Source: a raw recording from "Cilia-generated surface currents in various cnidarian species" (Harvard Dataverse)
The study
Live cnidarians of many groups (corals, anemones, corallimorpharians, zoanthids, octocorals, hydrozoans, scyphozoans, cubozoans and a staurozoan) were filmed with fluorescent beads to trace any water movement along the body surface, as part of work on cilia and surface currents. There are usually three specimens or colonies per species, with no recorded treatments or controls.

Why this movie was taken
It is one recording of that survey, Hydractinia sp. specimen #1, a hydroid whose polyps rise from an encrusting mat. A concentrated suspension of 1-5 µm beads was applied; when is not recorded. Single view, colour camera, red fluorescence lighting. Beads are bright dots, clumps or clouds, and discs when out of focus; glow enlarges them. Tissue and background tints depend on the lighting; neither tissue nor cilia are recorded as stained. Orientation and µm/pixel are unknown; the round black border is the edge of the optics. The excerpt, chosen for a steady view, covers 12.0-32.0 s of a 134 s video: 300 frames, 0.0667 s apart, one frame in 2 kept, dark margins cropped. Beads can also move by sinking, leftover flow or the animal's own movements, and can stick in mucus; view, focus or brightness changes may come from the camera or operator.

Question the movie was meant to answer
Do beads move along the animal's surface, and if so, where, in what direction and how fast?

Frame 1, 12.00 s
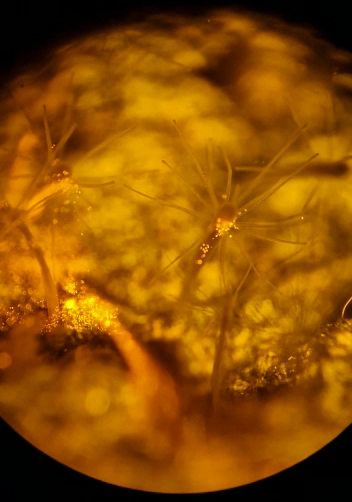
This is a Hydractinia colony, in which slender feeding polyps rise from a shared encrusting mat. Each polyp is a two-layered tube ending in a mouth-bearing cone, the hypostome, ringed by thread-like tentacles. In hydroids generally, stinging cells on the tentacles catch prey, epitheliomuscular cells bend or shorten the polyp, and flagellated gastrodermis helps move fluid through the cavity that links polyps via the mat. That circulation is internal. The beads test whether the outer surface also drives water, as ciliated epithelia do in many corals. If it does, beads should travel steadily along the tissue in a consistent direction; if not, they should settle, drift passively or ride on polyp movements.

The polyps now look relaxed and ready to feed: the central one holds its long tentacles splayed around its head, and its neighbour is similarly open. Beads have gathered on the central head near the tentacle bases, with a short trail beside the column, while most tentacles carry few. A much larger deposit lies over the mat near the neighbour's foot. Mucus probably holds these clumps, but settling or earlier capture could also have placed them there. One frame cannot show whether any surface current exists.

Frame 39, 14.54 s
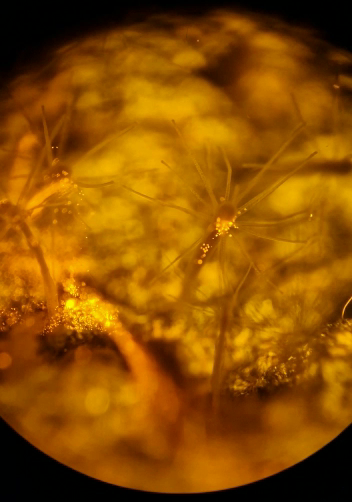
The central polyp stays open and posed to feed, and its outer surface moves no beads noticeably. The clumps at the tentacle bases and beside the column keep their places for 2.5 s, so they are held, probably by mucus, rather than carried along the epidermis. The bead deposit on the mat keeps its arrangement too, although beads around the neighbour's foot shift very slightly toward the central polyp's side.

The tentacles do move, most of all in the neighbouring group. One long tentacle already crosses its upright companion near the base, and in the first second and a half its shaft and tip swing back toward that companion, so the crossing climbs; then it slows. Only this tentacle sweeps while its companion stays put, so bending by its own epitheliomuscular cells is likely, though water could nudge a thin tentacle. One bead near the end of a central tentacle creeps outward, mostly in the first second, as the tentacle's far end shifts with it, so it may ride on stretching or swinging tissue.

In open water away from the tissue, several isolated beads drift along similar slanting paths. With no visible link to a body surface, this fits sinking or leftover flow better than ciliary transport.

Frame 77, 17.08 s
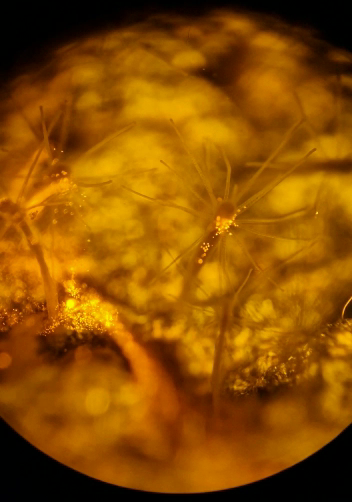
The colony is still making slow postural adjustments. The bead clusters on the central head and column keep their arrangement, so about five seconds now pass without detectable transport along that polyp's epidermis. Near the neighbour's foot the beads are not quite still: scattered ones draw into a thin line and creep toward the central polyp's side, while the main deposit hardly moves. A mucus film yielding slightly would explain this, but gentle flow or cilia could also pull on it.

In the neighbouring group the long tentacle edges only a little further across its upright companion. The larger movement belongs to a blurred, rounded extension behind it, which in about a second leans the opposite way, toward the tentacles, and shortens until the tentacle crosses it. Neighbouring beads on the adjacent head barely shift, so water pushing everything alike is a poor explanation. If the extension is a polyp, epitheliomuscular bending or contraction is likely; defocus leaves its identity open.

The bead at the central tentacle's end steps outward mid-interval, then pauses just past the visible tip, so it may not be attached to that tentacle. Near the neighbour, two close beads separate as one drifts away faster, which probably reflects weak local flow or sinking rather than a ciliary stream.

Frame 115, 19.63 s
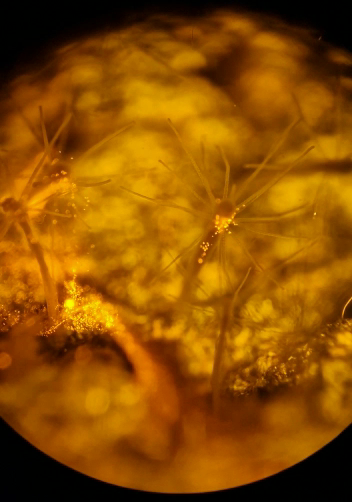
The colony keeps its feeding posture, and the clusters on the central head and column still hold their arrangement. The bead layer by the neighbour's foot continues a very slow creep toward the central polyp's side, with its thin line of beads tightening and lengthening. The foot itself stays put, so these beads slide relative to the polyp; their pace is too slow, and their cause too uncertain, to call it a ciliary stream.

The neighbouring polyp's long tentacle reverses. It swings back away from its upright companion, so their crossing point slides down and its tip moves further to the far side. A local movement that changes direction while the companion stays nearly still fits slow epitheliomuscular bending. Several loose beads around that head drift outward and slightly toward the mat.

Several central tentacle tips shift very slightly to the same side, and the bead near one tentacle's end comes back a little from its earlier outward creep. That return weakens the case for steady outward surface transport. A weak flow swaying the crown could explain the shared shift, though a gentle lean of the polyp is also possible.

In open water, an isolated bead follows a slanting path across the space above the central polyp, again more like sinking or residual flow than a surface-driven current.

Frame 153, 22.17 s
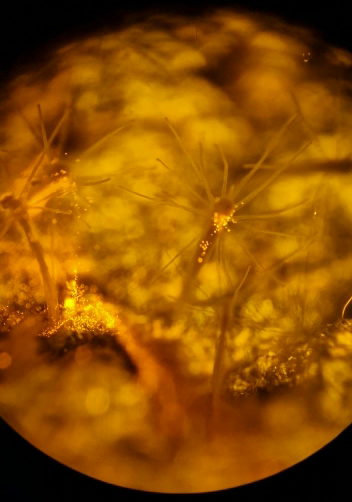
The clearest change is in a thick, blurred body in front of the mat, which arches down from the bead-laden deposit. Its broad far part gradually fades and narrows, and the whole arch shifts slowly toward the central polyp's side. Static mat nearby keeps its focus, so refocusing is unlikely. If it is another polyp or a lobe of the colony, epitheliomuscular cells may be shortening or bending it. It could instead be a sheet of beads and mucus sliding off the deposit, because the in-focus bead layer beside it creeps the same way, though far more slowly.

The central crown leans slightly the opposite way, toward the neighbour, and its head rises; the head's clumps move with the tentacles, so those beads ride on the polyp rather than slide over its epidermis. The neighbour's crown shifts less, and its long tentacle drifts only a little back toward its companion. Shared leaning fits weak flow, though active bending remains possible. The bead beyond the central tentacle's end stays almost still, so it does not move with the crown.

Far from the polyps, a few beads drift together on a slanting path, again suggesting passive transport.

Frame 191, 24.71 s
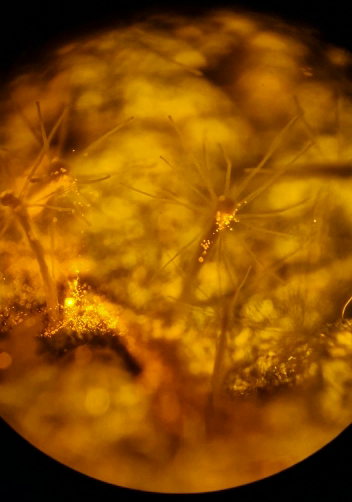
The thick, blurred body in front of the mat keeps changing. Its continuous arch begins to break into a rounded mass near the dark hollow and a paler oval beyond, while its connection to the bead deposit fades. The deposit now creeps faster in the same direction. A polyp bending through the focal plane or contracting could break up this way, but so could a bead-laden mucus sheet sliding off the mat; defocus leaves this open.

The central polyp leans slightly further toward its neighbour until about 24.3 s, then reverses and starts swinging away in the last few frames, carrying its head, tentacles and bead clumps together. Nothing slides visibly along its epidermis.

Loose beads begin to share a new drift. Several beside and below the neighbour's head move outward together, and two that had been descending there turn upward, while beads attached to that head barely move. This points to water moving past the polyps, slowed near tissue, rather than a stream hugging the surface. Elsewhere the isolated bead beyond the central tentacles moves toward the mat, mostly in the first half, then nearly stops, and a bead high in open water slows its descent and turns sideways. The flow is therefore uneven, and tethering of the isolated bead to a tentacle is less likely.

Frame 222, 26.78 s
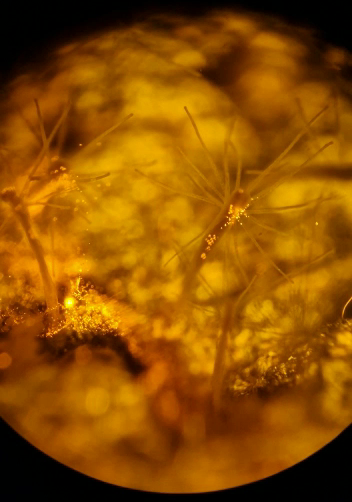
The central polyp now bends decisively at its column. Its head swings away from the neighbour, mostly in the first second, then lateral motion slows while the head rises. The head moves more than twice as far as the lower column beads, as expected of a stalk flexing above an anchored base. Beads keep their rough grouping, but the gap between head and column clumps widens by about a sixth. The column is probably lengthening or turning to show more of its length; slight sliding over the epidermis cannot be excluded.

Muscle and water could both contribute. In Hydractinia generally, epithelial muscle works against fluid in the polyp cavity, so contraction on one side could produce such a lean, and the neighbour's crown does not follow. However, loose beads near the neighbour drift the same way, some speeding up as the head swings, and a foreground polyp's tentacle also shifts that way. The isolated bead beyond the tentacles hardly moves, so any flow is uneven. I favour muscle only weakly.

The bead layer on the mat is not still. It creeps toward the central polyp's side at its fastest, about one sixteenth of a column width per second, while the bare mat and the neighbour's foot stay put. Sliding mucus dragged by the same flow is a plausible cause; slow ciliary transport is another.

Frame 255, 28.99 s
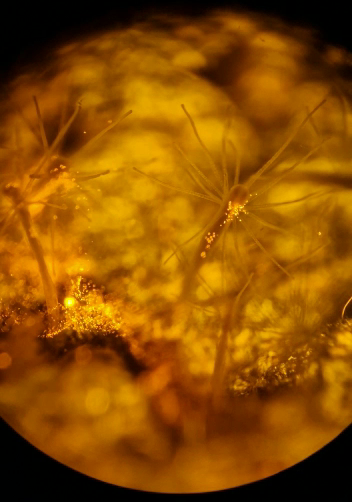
The central polyp has finished its strong bend and settles into its new posture. Its head rises slightly and drifts a little back toward the neighbour, while the dome of the hypostome becomes more distinct and one upper tentacle blurs. The head is therefore probably tilting or turning in depth, through small adjustments in epitheliomuscular tension. Head and column beads keep their arrangement and the gap between them hardly widens further, which supports column flexing, rather than sliding over the epidermis, as the cause of that earlier change.

The neighbour's crossing tentacle swings further over at its tip, much more than its head moves, consistent with local bending, although the surrounding water is also moving.

At least six loose beads rise around and beyond the neighbour's crown, including some clear of its tentacles, while the isolated bead beyond the central tentacles drifts toward the mat. Sinking cannot explain both directions, so slow, uneven water motion is likelier. A current from the crown could contribute, but beads well away from it rise too and attached beads do not stream. On the mat, the bead layer keeps creeping toward the central polyp's side, more slowly than before.

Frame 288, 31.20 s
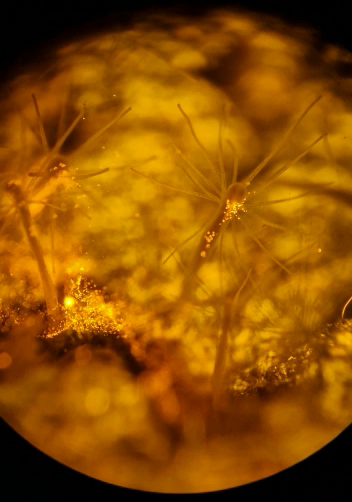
The central polyp keeps fine-tuning its new posture while its surface beads hold their arrangement. Its head rises slightly and continues back toward the neighbour, and the hypostome looks broader and clearer. One outer tentacle sharpens while others beside it stay blurred, so the crown is probably turning in depth under small changes in epitheliomuscular tension. The neighbour's head and tentacle tips also move a little away from the mat. Slight lengthening of both polyps or a gentle push from water could explain this.

Loose beads rise across the whole space between the two polyps, not only beside the neighbour's crown: there, the outer of two beads climbs past the tentacle tips, roughly twice as fast as the one nearer the tentacle. Meanwhile the isolated bead beyond the central tentacles approaches the mat, then slows. A rise this broad, fastest away from tissue, fits uneven residual flow better than a current made by one crown.

The bead layer on the mat now barely creeps. Nearly 20 seconds have shown no stream of beads along the polyps' epidermis; the only beads to travel along a surface are those on the mat, slowly and as a layer. Mucus-held beads could still hide slow surface flow.

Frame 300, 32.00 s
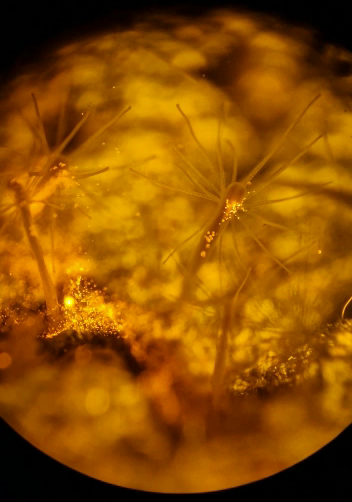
The colony ends the excerpt in a steady feeding posture, with no sign that the polyps' epidermis carries beads. The central head barely moves; a few of its tentacle tips drift slightly back toward the neighbour, as expected if epitheliomuscular tension is settling after the bend. Bead clumps on the head and column keep their places, and the layer on the mat has almost stopped creeping.

Around the neighbour's crown, three loose beads rise steadily and roughly in parallel: one alongside a tentacle, one off the head and one above the tentacle tips. The highest, well clear of tissue, moves fastest, while beads attached to the head stay still. This points to water drifting past the polyp, slowed near its surface, rather than a stream driven along the epidermis, though differences in depth could contribute. Meanwhile the isolated bead beyond the central tentacles creeps toward the mat, so the flow is uneven or that bead is sinking.

These 20 seconds therefore show polyp posture changes, passive bead drift and a slow slide of the bead layer over the mat. They do not rule out weak ciliary flow, either hidden by mucus or helping to move that layer.

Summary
In this Hydractinia colony, feeding polyps rise from a shared mat whose canals join their cavities (PMC7098123). In hydroids generally, epitheliomuscular cells working against fluid in the polyp cavity extend and bend the column. At 12 s the polyps were open with tentacles spread, and beads were already lodged on the central head, upper column and mat. From 12 to 20 s one long tentacle of the neighbouring group, already crossing its companion, swung back and forth. From about 20 to 27 s a blurred foreground body shifted and broke from an arch into separate patches; it may be a bending polyp or lobe, or bead-laden mucus sliding off the mat. The central polyp leaned slightly toward its neighbour, then from about 24.3 s swung sharply away, mostly within about 1.5 s, and settled with small turns until 32 s. Beads on the polyps rode with the tissue, while the bead layer on the mat crept slowly and loose beads drifted on differing paths. Mucus probably holds the attached beads, though this was not tested.

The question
This movie answers the question partly. On the polyps, no sustained bead transport was visible: clumps on the central head and column kept their grouping from 12 to 32 s. The gap between them widened mainly during the sharp bend (24.7 to 26.8 s), better explained by the column flexing or turning.

On the mat, beads did move. The layer beside the neighbour's foot slid toward the central polyp's side by somewhat more than half that neighbour's column width in 20 s, and some beads near the foot by about a whole width, while bare mat and the foot stayed put. It was slow at first, fastest at about 24 to 26 s (about one sixteenth of a column width per second), and nearly stopped by 32 s. From about 23 s loose beads near the neighbour drifted the same way, then rose, so drag by uneven water flow on a mucus film is a likely cause. Ciliary transport or gravity cannot be excluded. Because scale is unknown, no absolute speed can be given, and one specimen cannot settle the species.

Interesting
1. The sharply outlined neighbouring column appears to lengthen: its head ends further from a fixed foot (compare 17.08, 24.71 and 32.00 s), while the central head also rises. In a related hydroid, polyps pump fluid through the shared canals (PMC4567339), so fluid moved from elsewhere in the colony might extend both; that link is a guess. Elongation is moderately likely, though tilt could mimic it. Film from two angles with dye in the cavity, and compare after cutting the stolons.

2. Beads cling below the central hypostome and on the upper column, while the dome and most tentacles carry few. Local mucus could make that zone sticky, or beads may simply have landed there. The pattern is clear in this polyp; its cause is uncertain. Stain mucus and apply beads evenly from several directions.

3. The central polyp bent without the neighbour's crown following, which suggests polyps can act individually. But loose beads drifted the same way, and some sped up at that moment, and the bead layer on the mat slid fastest then, so a push from the water may have contributed; my confidence is low to moderate. Track many polyps and the mat layer in still water, then after muscle relaxation, and with cilia arrested.

